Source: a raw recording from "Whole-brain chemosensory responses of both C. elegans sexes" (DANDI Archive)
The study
Adult C. elegans hermaphrodites and males (NeuroPAL strain, GCaMP6s in all neuronal nuclei) are held in a U-shaped microfluidic trap with head and tail in one field. Food, pheromone, odour, salt, osmotic and toxic cues flow past the nose in random order, 15 s each then 45 s of buffer, to compare the sexes.

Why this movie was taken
It is one of many recordings, not chosen for what it shows, and may be uneventful. An adult hermaphrodite receives E. coli OP50 supernatant (food) from 15.0 to 30.1 s, its first presentation in the recording, with buffer before and after. Left panel: whole field, head left (nose up), tail right, mid-body out of view; green is GCaMP6s (brighter means more calcium), magenta a calcium-insensitive red nuclear marker. Small specks along the body can be gut autofluorescence. Right panel: the same head enlarged 2x, GCaMP6s alone in gray. Spinning-disk volumes, maximum projection of 23 planes, so depth is lost; 160 frames, about 0.38 s apart, 0 to 59.77 s; 0.4 µm pixels (left panel). Contrast is fixed; motion and bleaching are uncorrected. No neurons are labelled by name.

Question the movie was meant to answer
Does calcium in head or tail neuronal nuclei change around the food stimulus, and if so where and when?

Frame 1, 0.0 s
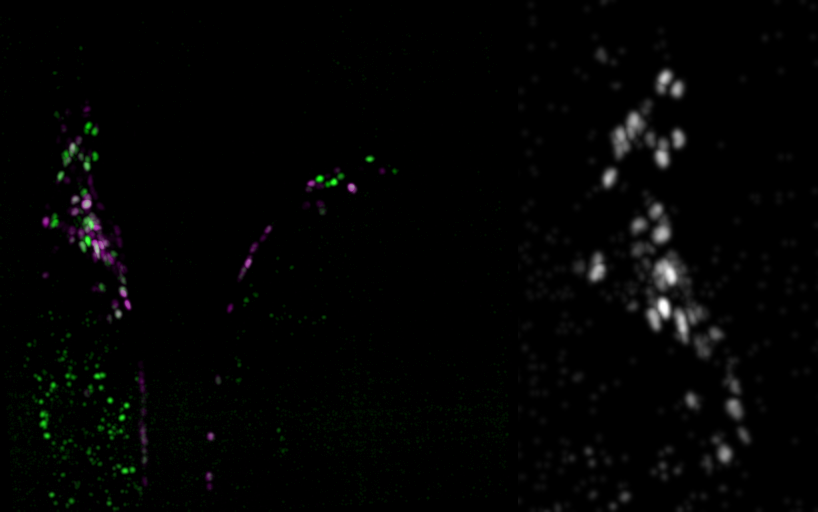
The hermaphrodite's nervous system is in buffer, 15 s before its first taste of food in this recording, so this frame sets the baseline. Its 302 neurons cluster mainly in ganglia around the pharynx and in the tail, joined by the ventral nerve cord. Here the head nuclei form an anterior group behind the nose and a denser group further back, probably the ganglia around and behind the nerve ring. A thin file of marker-positive nuclei continues down the body as motor neurons of the cord, and a small cluster marks the tail ganglia.

In other work, amphid sensory neurons with endings at the nose detect bacterial metabolites. Some depolarise when food arrives, while others, such as AWC, are suppressed by attractive odours and fire on their removal. Interneurons then bias locomotion and feeding. Depolarisation admits calcium, which reaches the nucleus and brightens GCaMP6s there with some delay, so responses may last for seconds.

A few posterior head nuclei and several tail nuclei already shine strongly, while many marker-positive nuclei show little GCaMP6s signal. That could reflect ongoing spontaneous activity or unequal sensor expression; one frame cannot separate them. The scattered specks along the body are probably gut granules, not neurons.

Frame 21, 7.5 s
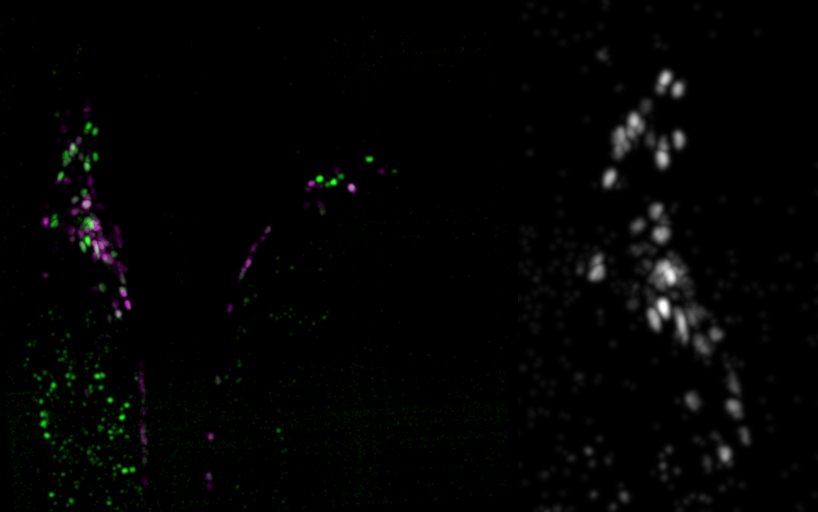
The nervous system stays close to its starting state while buffer still flows, with food 7.5 s away. The anterior head group, the brightest posterior head nuclei and the main tail nuclei keep nearly the same GCaMP6s signal throughout. Brief calcium transients would probably have decayed partly over this time, so the bright nuclei more likely reflect steady calcium, as in tonically depolarised neurons, or simply more sensor. The movie still cannot separate these two, and the very brightest cores sit at the top of the display range, so small rises there could be hidden.

A few posterior head nuclei do change. At the front of the group is a trio: a front member, a side member and a larger one just behind the front. The side member dims by about a quarter and the largest by about a fifth, while the front member is steady. In the other direction, a nucleus near the rear of the group brightens by about three quarters. The calcium-insensitive marker halves in the side member and nearly doubles in the rear nucleus, so these neurons are probably moving in depth rather than changing their calcium.

Food has not arrived, so none of this is a food response. The head moves less than 0.2 µm within the image plane, but the marker shows that depth is not stable, so GCaMP6s changes in single nuclei must be judged against it.

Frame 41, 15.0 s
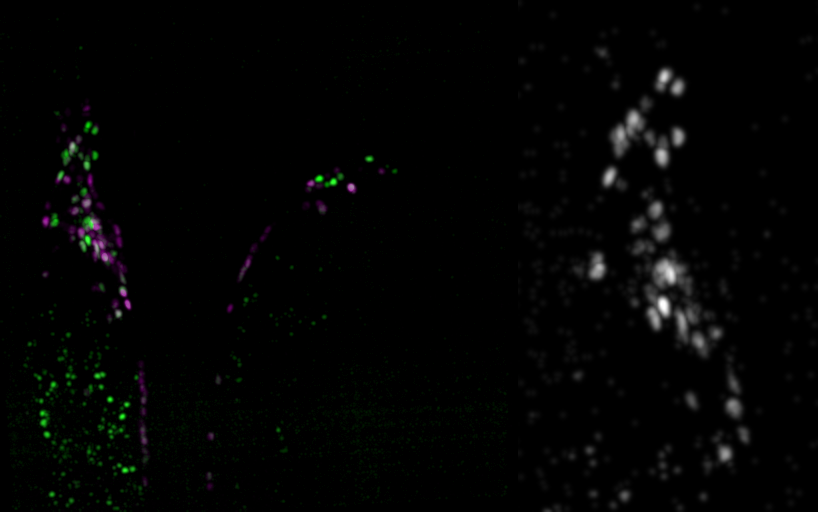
The nervous system reaches food onset close to its resting pattern. The anterior head group, the brightest posterior head nuclei and the main tail nuclei hold nearly steady GCaMP6s signal throughout the buffer period. That persistence over 15 s strengthens the case for stable calcium or high sensor level rather than brief transients.

Several posterior head nuclei drift before any food. The largest member of the trio at the front of the group has lost about half its signal since the start, and an elongated nucleus further back has lost about a third, while the trio's front member holds and its side member stays at its lower level. The nucleus near the rear of the group goes the other way, reaching about two and a half times its starting signal by 10 s and then levelling off. Spontaneous calcium changes occur in interneurons and motor neurons of immobilised worms. Here, however, the calcium-insensitive marker falls in the dimming nuclei and rises in the brightening one. It also fades in the cord near the tail and strengthens in a dim tail nucleus. A slow tilt or depth drift, probably of the whole body, therefore explains most of this.

Food is only now being switched on, so these changes precede it and cannot be responses to it. Any food response must stand out against this drift and exceed the change in the marker.

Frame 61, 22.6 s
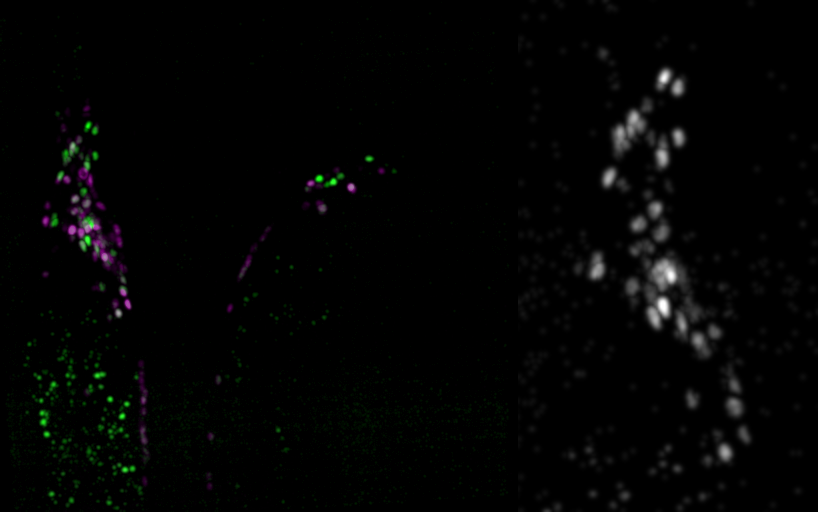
In the first half of the food pulse, the head shows two candidate calcium rises but no broad response. A nucleus on the side of the posterior group, near the outlying bright pair, is barely detectable at onset, emerges around 19 s and reaches a plateau by about 21.5 s. The side member of the trio also brightens from about 18 to 19 s, by about 40%. This timing would suit a sensory neuron or a downstream interneuron, given delivery and nuclear calcium delays.

However, the calcium-insensitive marker rises at the same sites and no later than GCaMP6s. It starts to climb by 17 to 18 s and more than triples in the side nucleus and more than doubles in the trio's side member. Other cells in the middle of the posterior group, and a ring-shaped marker-positive profile just noseward of it, also appear from about 16.5 to 20 s with little GCaMP6s. Cells are probably being carried into better focus by a movement that begins 1 to 2 s after the switch. The worm could be moving its head on tasting food, or the change of flow could be pushing it; the movie cannot tell which.

The trio's largest member and the elongated posterior nucleus keep dimming along with their marker, continuing their pre-food decline. The anterior group, brightest posterior nuclei and main tail nuclei remain nearly steady. Whether the two rises reverse after food leaves will test their link to it, but only a change beyond the marker's would show calcium.

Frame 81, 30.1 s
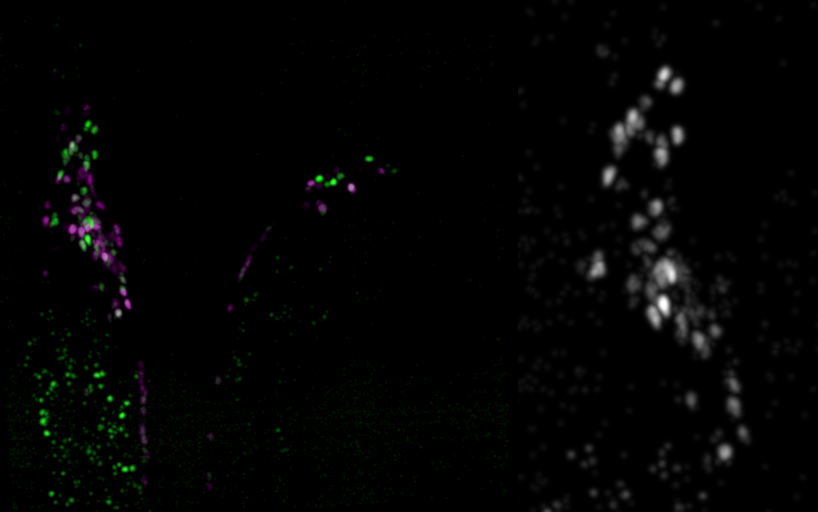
The food pulse ends without the head or tail neurons showing a clear, coordinated calcium response. The anterior head group, the brightest posterior nuclei and the main tail nuclei keep nearly the same GCaMP6s signal through the rest of the pulse.

The side nucleus that emerged after onset does not build further. It wavers and is slightly fainter by 30.1 s, while food is still present. The trio's side member climbs to a peak at about 25 to 27 s, some 65% above its level at food onset, and then falls by about a fifth before the pulse ends. Adapting calcium could do this, but the marker in this nucleus peaks and falls at the same time, so the cell is more likely moving through focus. The ring-shaped marker profile that appeared early in the pulse is also fading. The trio's largest member keeps dimming with its marker, and the elongated posterior nucleus stays dim.

In other work, food can inhibit neurons such as AWC, which may lower calcium little in an already dim nucleus. Their rebound on food removal would be more visible, so the return to buffer is the next test.

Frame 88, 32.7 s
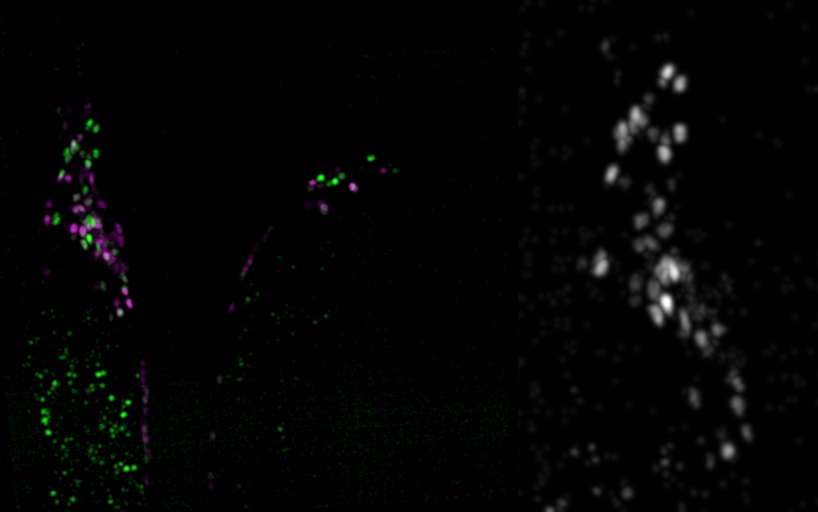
The head and tail neurons show no clear calcium response in the first 2.6 s after the switch back to buffer. The anterior group, the brightest posterior nuclei and the main tail nuclei hold their GCaMP6s signal. The two nuclei that rose during food are both already declining: the side nucleus is down by roughly a quarter since 30 s, and the trio's side member continues the fall it began before food left. The marker falls clearly in the trio's side member, and in the side nucleus it is only starting to weaken. A dim nucleus just behind the trio becomes slightly more distinct around 32 s, but its marker strengthens with it, so this is not good evidence of an OFF response. The elongated posterior nucleus stays dim.

Between 32.3 and 32.7 s, head nuclei, tail nuclei and gut granules all step together by about 0.6 µm, so the whole worm shifts in the trap or field of view; this is not a neural event.

This silence does not yet rule out an OFF response. Food must first wash away from the nose, and AWC-type neurons, released from inhibition, must then depolarise and raise calcium in the nucleus. In other work, calcium in AWC begins to rise within about 1 s of odour removal and peaks within about 10 s (PMC3426523), so the next several seconds are the more telling test.

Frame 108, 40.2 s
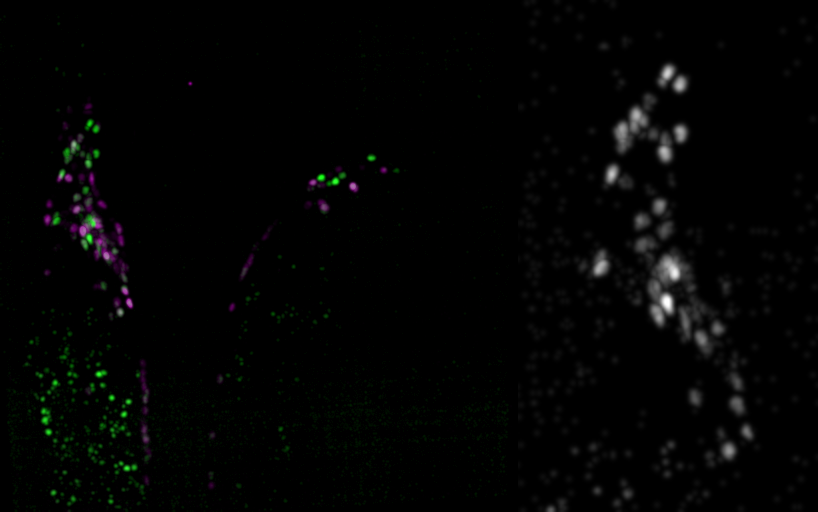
The side nucleus of the posterior head group now loses its GCaMP6s signal. It is still visible at 33.8 s, weaker by 35.3 s and almost gone by about 37 to 38 s. It appeared about 4 s into food and fades mainly about 3 to 7 s after the switch back to buffer, as expected if a food-activated neuron relaxes once the cue washes away and nuclear calcium is cleared. The trio's side member falls over the same period, to about half its peak during food.

However, the calcium-insensitive marker also weakens at both sites, just as it strengthened earlier, so a reversible movement in depth remains the likelier explanation. At the same time the marker grows in a neighbour just behind the trio, where GCaMP6s also creeps up, which is what a slow shift of focus through the group would do. The timing fits a movement set off by food or by the change of flow, and gives no separate evidence for calcium.

The anterior group, brightest posterior nuclei and main tail nuclei remain steady. In other work, head neurons that respond to bacterial cues typically reach their maximum within 15 s of the change (PMC13661047). Ten seconds after removal, no strong AWC-like OFF response is visible, though a weak one could be hidden in the crowded ganglia.

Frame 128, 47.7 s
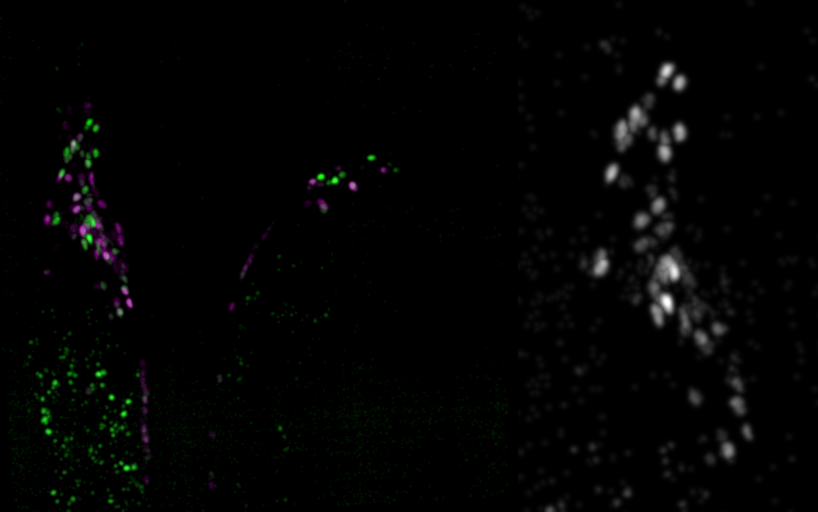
The nervous system stays near its resting pattern from 10 to 17.6 s after the switch back to buffer. The anterior head group, the brightest posterior nuclei, the outlying pair and the main tail nuclei hold their GCaMP6s signal, and the side nucleus that faded earlier does not reappear. A strong, slow-building OFF response of the AWC type is therefore increasingly unlikely among the resolved nuclei, although a weak or brief one could be missed.

The clearest change is in the trio's side member, which brightens by roughly 40%, mostly from about 43 s, while its marker more than doubles. This repeats, with only buffer flowing, the rise it showed during food. A cell that can do this without a cue is probably moving in and out of focus, which weakens its link to food.

One or two barely detectable spots also emerge just noseward of the trio from about 44 s. They stay close to background, and the marker strengthens there too. Starting about 14 s after food removal, they are late for a direct sensory response, so a depth shift is the likelier cause.

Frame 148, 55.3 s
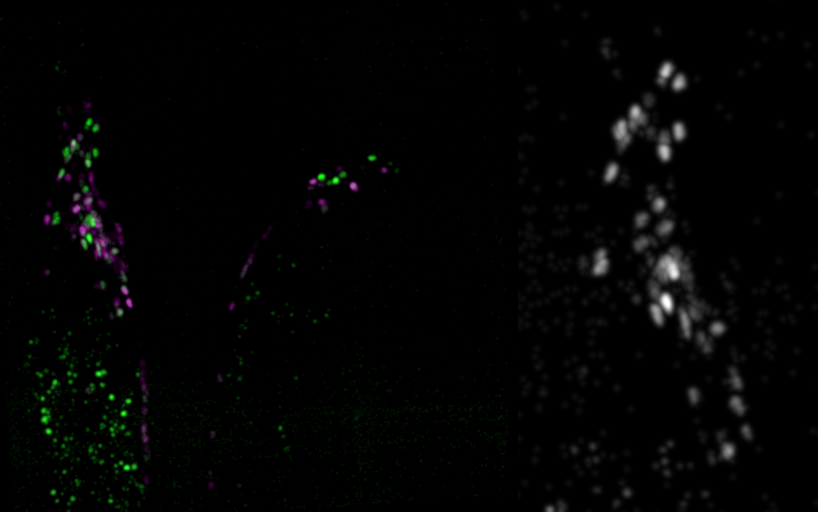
The nervous system remains near its resting pattern 18 to 25 s after the switch back to buffer, with no coordinated calcium change in head or tail. The anterior group, the brightest posterior nuclei, the outlying pair and the main tail nuclei hold their GCaMP6s signal. The side nucleus that faded after food stays dark, and the very faint spots noseward of the trio do not build, so they were probably not a growing response.

Several posterior head nuclei now reverse their slow drift. The nucleus near the rear of the group loses about half its signal, and the trio's side member fades by about a quarter. The trio's largest member, just behind the front one, brightens by about a third, mostly after 52 s, and the elongated nucleus begins to recover. Spontaneous calcium changes in interneurons could go in opposite directions like this. However, the calcium-insensitive marker moves the same way as GCaMP6s at each of these sites, and it also weakens in a dim tail nucleus. A tilt or depth shift reaching from head to tail is the likelier cause.

A delayed, sustained food-off response is now unlikely among the resolved nuclei, though weak or crowded neurons could still be missed.

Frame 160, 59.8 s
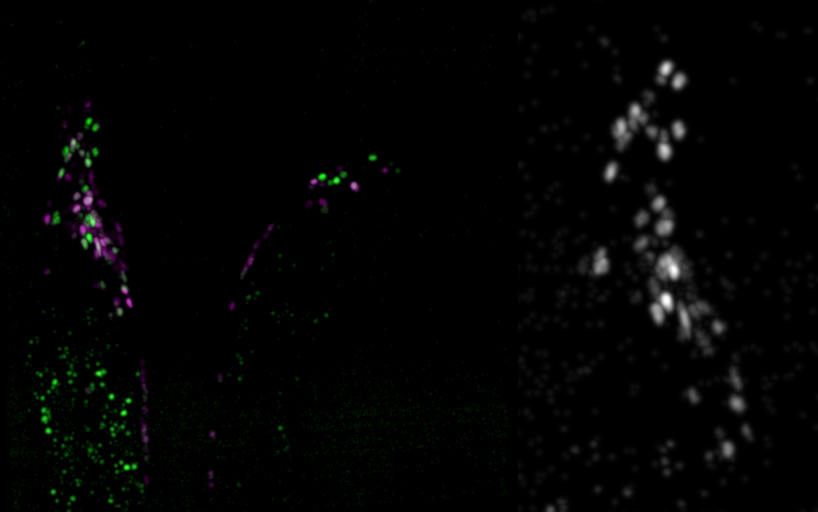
The nervous system ends the minute close to where it began, with no delayed response 25 to 30 s after the switch back to buffer. The anterior head group, the brightest posterior nuclei, the outlying pair and the main tail nuclei show no new rise in GCaMP6s signal, and the side nucleus stays dark.

The trio's largest member, just behind the front one, brightens by about two thirds, mostly by about 57.5 s, and the elongated posterior nucleus recovers by about 40%. Both approach, without fully reaching, their starting signal, while the nucleus near the rear of the group is back to its dim starting level. The calcium-insensitive marker returns strongly in the first two, stays low in the third and strengthens again in the cord near the tail. The worm is therefore probably rolling or tilting back toward its initial position, bringing the same cells into focus. A spontaneous calcium rise is possible but not needed to explain this.

Over the whole minute, the side nucleus has the most food-like time course, rising and fading around the pulse, yet its marker changed with it. This first food presentation therefore shows no convincing response in resolved nuclei. Weak sensory responses, or decreases in already dim neurons, could still be hidden; repeated presentations and motion-corrected traces would be needed to test them.

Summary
In *C. elegans*, sensory neurons with endings at the nose convert chemicals into voltage changes, and interneurons turn these into locomotion and feeding commands. Depolarisation admits calcium, which nuclear GCaMP6s reports with a delay. The anterior head group, the brightest posterior nuclei and the main tail nuclei held nearly steady signal for the whole minute, apart from a slow decline of about 10% in the bright posterior and tail nuclei, probably bleaching. Food (15.0 to 30.1 s) produced no broad response, and no strong, slow OFF response followed. One side nucleus of the posterior head group emerged around 19 s, held through the pulse and faded mainly between about 33 and 38 s. The trio's side member rose and fell with similar timing, then rose again from about 43 s in buffer alone. Other posterior nuclei drifted from before food: the trio's largest member and the elongated nucleus dimmed and partly recovered by the end, while a nucleus near the rear brightened by 10 s and dimmed again after 50 s. The calcium-insensitive marker moved with GCaMP6s in these nuclei, so they mainly report cells moving in depth.

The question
The movie answers this only partly. No resolved head or tail nucleus shows a convincing food-locked calcium change. Among 37 nuclei bright enough to follow, every GCaMP6s change above 20% at food onset, late in the pulse or in the first 8 s after removal went with a marker change in the same direction. The best candidate is the side nucleus: nearly absent at 15.0 s, present at 22.6 and 32.7 s, nearly gone by 40.2 s. Its marker began to rise by 17 to 18 s, no later than GCaMP6s, and fell again after food, so a depth shift is the likelier explanation. In a buffer-to-buffer control worm of the same dataset, GCaMP6s and marker also rise and fall together in individual nuclei, so such changes need no cue. In other work, ON and OFF neurons reach their maximum within 15 s of a bacterial change (PMC13661047), a window this movie covers. A response of about 50% would have been found in most of the nuclei followed, but one of 30% would have been missed in about two fifths. Decreases in dim neurons and events in crowded ganglia could also be missed, and one presentation cannot show repeatability.

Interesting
1. Posterior head nuclei drift between two patterns. The elongated nucleus and the trio's largest member are high at 0 and 59.8 s, while a nucleus near the rear and a dim tail nucleus are higher in between. Opposed motor-command states, inferred from recordings of immobilised worms (PMC6624016), could look like this. A slow body roll is likelier, because the marker follows the same courses and the changes begin before food. Confidence in movement is high. Test with marker-normalised, volume-tracked traces and NeuroPAL identities.

2. A faster set of marker changes spans the food pulse. Several posterior cells and a ring-shaped profile appear in the marker from about 16.5 to 21 s; the ring and the side nucleus then fade, mostly by about 40 s. The worm may move its head on tasting food, or the change of flow may push it; both are guesses. Test by comparing repeated food pulses with buffer-to-buffer switches in the same worm while tracking posture in three dimensions.

3. The same anterior head nuclei stay bright for the whole minute, through food and its removal, with a group mean within about 4% of the start. They may be tonically active or simply sensor-rich. Persistence is well supported; its cause is unknown. Test by silencing those neurons, or by comparison with a calcium-insensitive GFP driven by the same promoter.

